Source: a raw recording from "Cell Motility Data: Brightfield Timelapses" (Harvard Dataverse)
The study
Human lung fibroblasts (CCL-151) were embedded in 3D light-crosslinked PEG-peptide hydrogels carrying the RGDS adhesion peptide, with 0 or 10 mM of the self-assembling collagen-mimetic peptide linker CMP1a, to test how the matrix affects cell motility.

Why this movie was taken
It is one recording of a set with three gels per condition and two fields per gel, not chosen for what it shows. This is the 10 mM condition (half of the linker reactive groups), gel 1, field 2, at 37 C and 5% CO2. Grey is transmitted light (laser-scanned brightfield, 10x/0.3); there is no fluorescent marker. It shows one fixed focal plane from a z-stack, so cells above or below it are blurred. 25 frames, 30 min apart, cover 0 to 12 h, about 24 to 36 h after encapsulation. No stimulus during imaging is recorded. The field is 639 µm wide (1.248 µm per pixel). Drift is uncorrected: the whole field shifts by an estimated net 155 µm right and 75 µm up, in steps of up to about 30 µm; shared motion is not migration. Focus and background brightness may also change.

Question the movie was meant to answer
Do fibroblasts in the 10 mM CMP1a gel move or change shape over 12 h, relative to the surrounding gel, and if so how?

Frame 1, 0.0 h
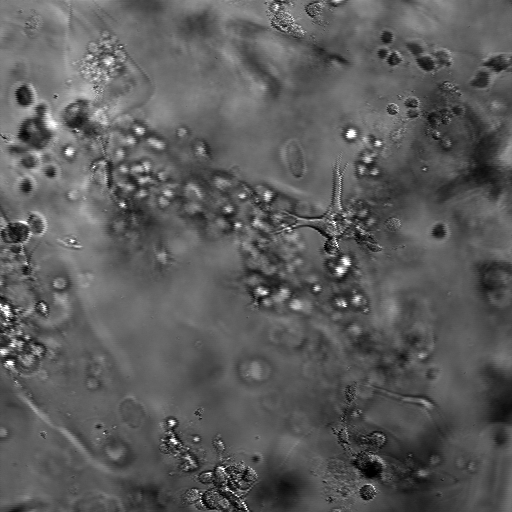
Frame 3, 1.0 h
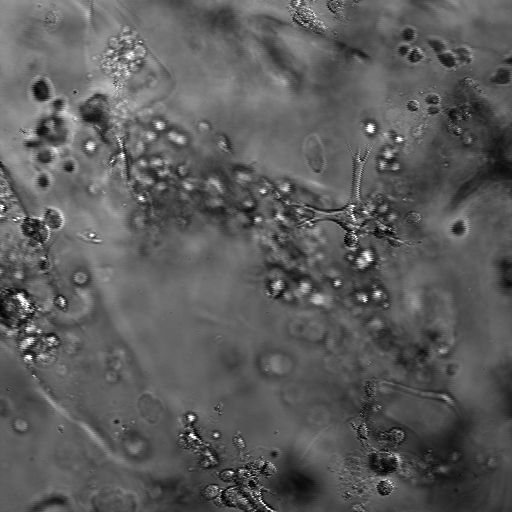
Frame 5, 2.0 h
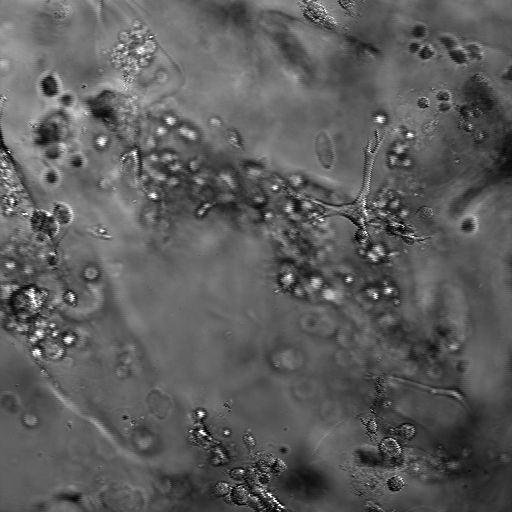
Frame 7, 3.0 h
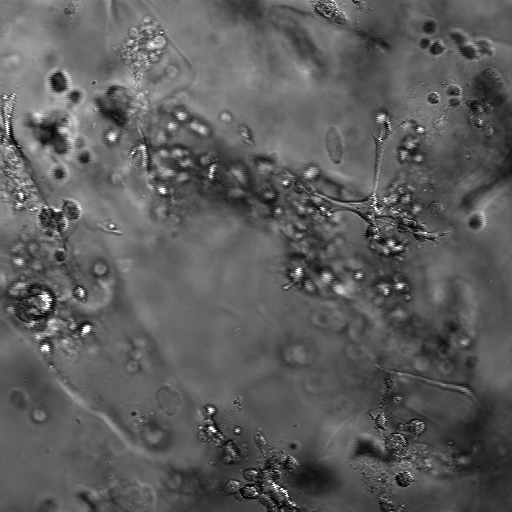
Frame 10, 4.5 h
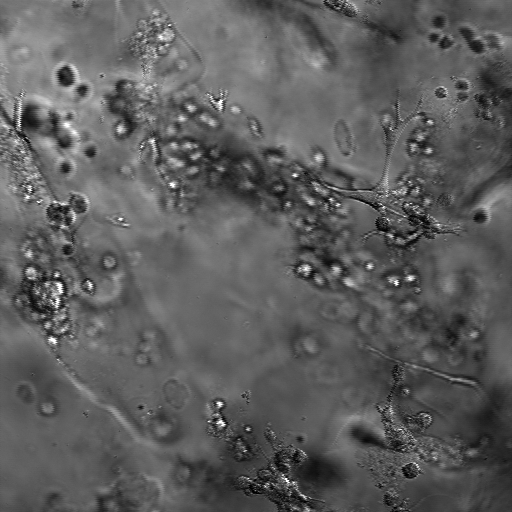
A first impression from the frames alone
The small migrating cell may make a closed round trip, ending where a star-shaped body lay at 0 h. Seen: a blurred star-shaped body lies below the dark cluster at 0-0.5 h and is absent from that place at 1.0 h. The small cell becomes distinct at the cluster edge at 2 h, runs beyond the far side by about 5-5.5 h and is back below the cluster at 12 h. If I carry the star's 0 h position forward by the shift of the nearby small spindle (about 154 µm right and 75 µm up), it falls within roughly 5-15 µm of the cell at 12 h, allowing for reading error and non-uniform drift. Inference: if the star is this cell, it travelled about 150-170 µm out and the same back, so its net displacement is near zero despite hours of steady travel. A reused channel, a softened track or confinement would each produce this, and so would chance. End-point displacement would score this fast cell as immobile. Identity between 0.5 and 2 h is not continuous.

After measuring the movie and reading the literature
Small cell retraces its own path through gel
One small cell in a synthetic gel moved up along a nearly straight route, turned and came back along the same route within a few micrometres, ending close to where it probably began, so a start-to-end measurement would call it nearly immobile.

One cell, in one movie, goes out and comes back on nearly the same line. It is the only one of four locomoting cells I could follow in six movies that does so; the other three go one way, two of them judged by eye.

What cannot be tested comes first. There is no z-stack and no label for matrix or proteolysis, so whether a channel exists, who made it, and at what depth the cell began are open. A search for a visible trace was uninformative.

What is seen: after removing drift with patches near the track, the cell leaves the lower edge of the dark cluster at about 2 h, passes up through it, emerges by 4 h, spreads a forked front, turns at 5.5-6.5 h, and returns to the lower edge by 9.5 h. Positions found without any guide put the return at 1.6-8.0 µm from the outward path between 6.5 and 10.5 h. It then continues into clear gel.

The closure depends on the star at 0-0.5 h. If that is the cell, start and end lie 4.5-9 µm apart, 2-17 µm using single landmarks, against a refutation limit of 30 µm. Identity is likely, about four in five: the star is gone from its spot by 1.0 h, a faint body at the cluster edge is then the only candidate of its strength nearby, and the 37-41 µm step is within the cell's range. The blur fits a focal plane that moved. But blind detection fails in frames 1-3, and without the star the last leg runs 22-45 µm past the blindly tracked outward path.

A result against a stronger reading: the route is nearly straight. The two legs differ by 4.2 µm rms, no less than their scatter about a single straight line, 3.9 µm. The kink I first thought telling is weak evidence. So a guiding seam or self-made passage is favoured, about three in four together, but a plain reversal along a straight course remains possible. A random-walk comparison makes chance unlikely, but is crude and made after the event.

The image is one plane, so depth differences between the legs are hidden. Drift, averaging or frame order did not create the movement, which is visible in single frames. At 12 h the cell already protrudes past its start, so "closed" partly reflects when filming stopped.

The source paper was not available. Path retrieval is known on 2D patterns (PMC8257581), and back-and-forth motion in 3D matrix (PMC9395190). What is left as new is a single example in a synthetic 3D gel. The scoring warning is already met in a PEG-gel study that counts excursion anywhere on the track (PMC3857815).

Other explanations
1. Pre-existing seam beside the cluster (about 40%): the route hugs bright bodies present from frame 1. Against: both ends run through apparently clear gel. Untested.
2. Self-made passage or adhesive footprint (about 33%): fits return through clear gel and forked fronts at 4.5 and 11.5 h. Against: no visible trace. Untested.
3. Reversal of polarity along an intrinsically straight course with no track (about 20%): favoured by the near-straight route (3.9 µm scatter); must still explain a straight return over many steps after a 2 h turn.
4. Star is another cell or debris (about 20%, independent of 1-3): single plane, blurred, guided detection. The 1.5-10.5 h retrace would stand; the closure would not.
5. Drift or registration artefact (<3%): 71 nearby patches agree.
6. Reversed or repeated frames (<1%): focus and neighbours progress while the cell returns.
7. Two cells exchanged at the turn (<5%): one body in every frame 4-7.5 h, though frames are 30 min apart.
8. Projection effect: one 2D plane, so the two legs could differ in depth by an unknown amount within the depth of focus; the 2D overlap is an upper limit on how well they coincide in 3D. No averaging made the track; the motion map subtracts a local time median, but the cell is visible in the single registered frames from 2 h.
"Closed" partly reflects where the movie stops: at 12 h a protrusion reaches about 20-25 px beyond the start (a check picture).

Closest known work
Nearest: PMC8257581 (opened): MDCK cells on 1D and 2D micropatterns leave long-lived footprints, retrieve their path, oscillate with amplitudes up to 500 µm and periods up to 20 h, and reverse at the edge of visited ground. Same: retracing, reversal, scale. Differs: 2D patterned surface, epithelial cells. Left as new: one example of a long retrace in a synthetic 3D gel, cause unknown.
PMC9395190 (opened): fibroblasts in cell-derived matrix, some moving back and forth about a central position; nucleus-free fragments oscillate with about 36 min between turns. Differs: shorter periods; no long retrace in the passages read.
PMC3857815 (opened): dermal fibroblasts and HT-1080 in MMP-degradable PEG gels, drift-corrected; scores distance-to-origin over total path, and counts a cell as migrating by excursion anywhere on its track, which already guards against the scoring pitfall. Retracing not seen in the passages read.
PMC10980809 (opened): hydrogel interfaces give preferred migration paths; no retracing in the passages read.
From memory only, not found by search: zyxin and oscillating tumour-cell tracks in 3D collagen.

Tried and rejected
Whole-field phase correlation alone: off by several px locally, replaced by patches. Blind motion maximum in frames 1-3: fails, lands on the refocusing cluster. Shared kink as proof of a track: rejected, outward-return mismatch 4.2 µm rms is no better than scatter about a straight line, 3.9 µm. Blind closure without the star: not obtained, 22-45 µm beyond the blind outward path at 11-12 h. Intensity across the path before and after, for a channel: uninformative. Random-walk null: rough, 69 scored runs. Second retracing cell in five movies by motion projection: none found, though the map shows the main and Gel1_Image1 cells clearly. Another mover left of the cluster (8.5-12 h): too tangled to score.

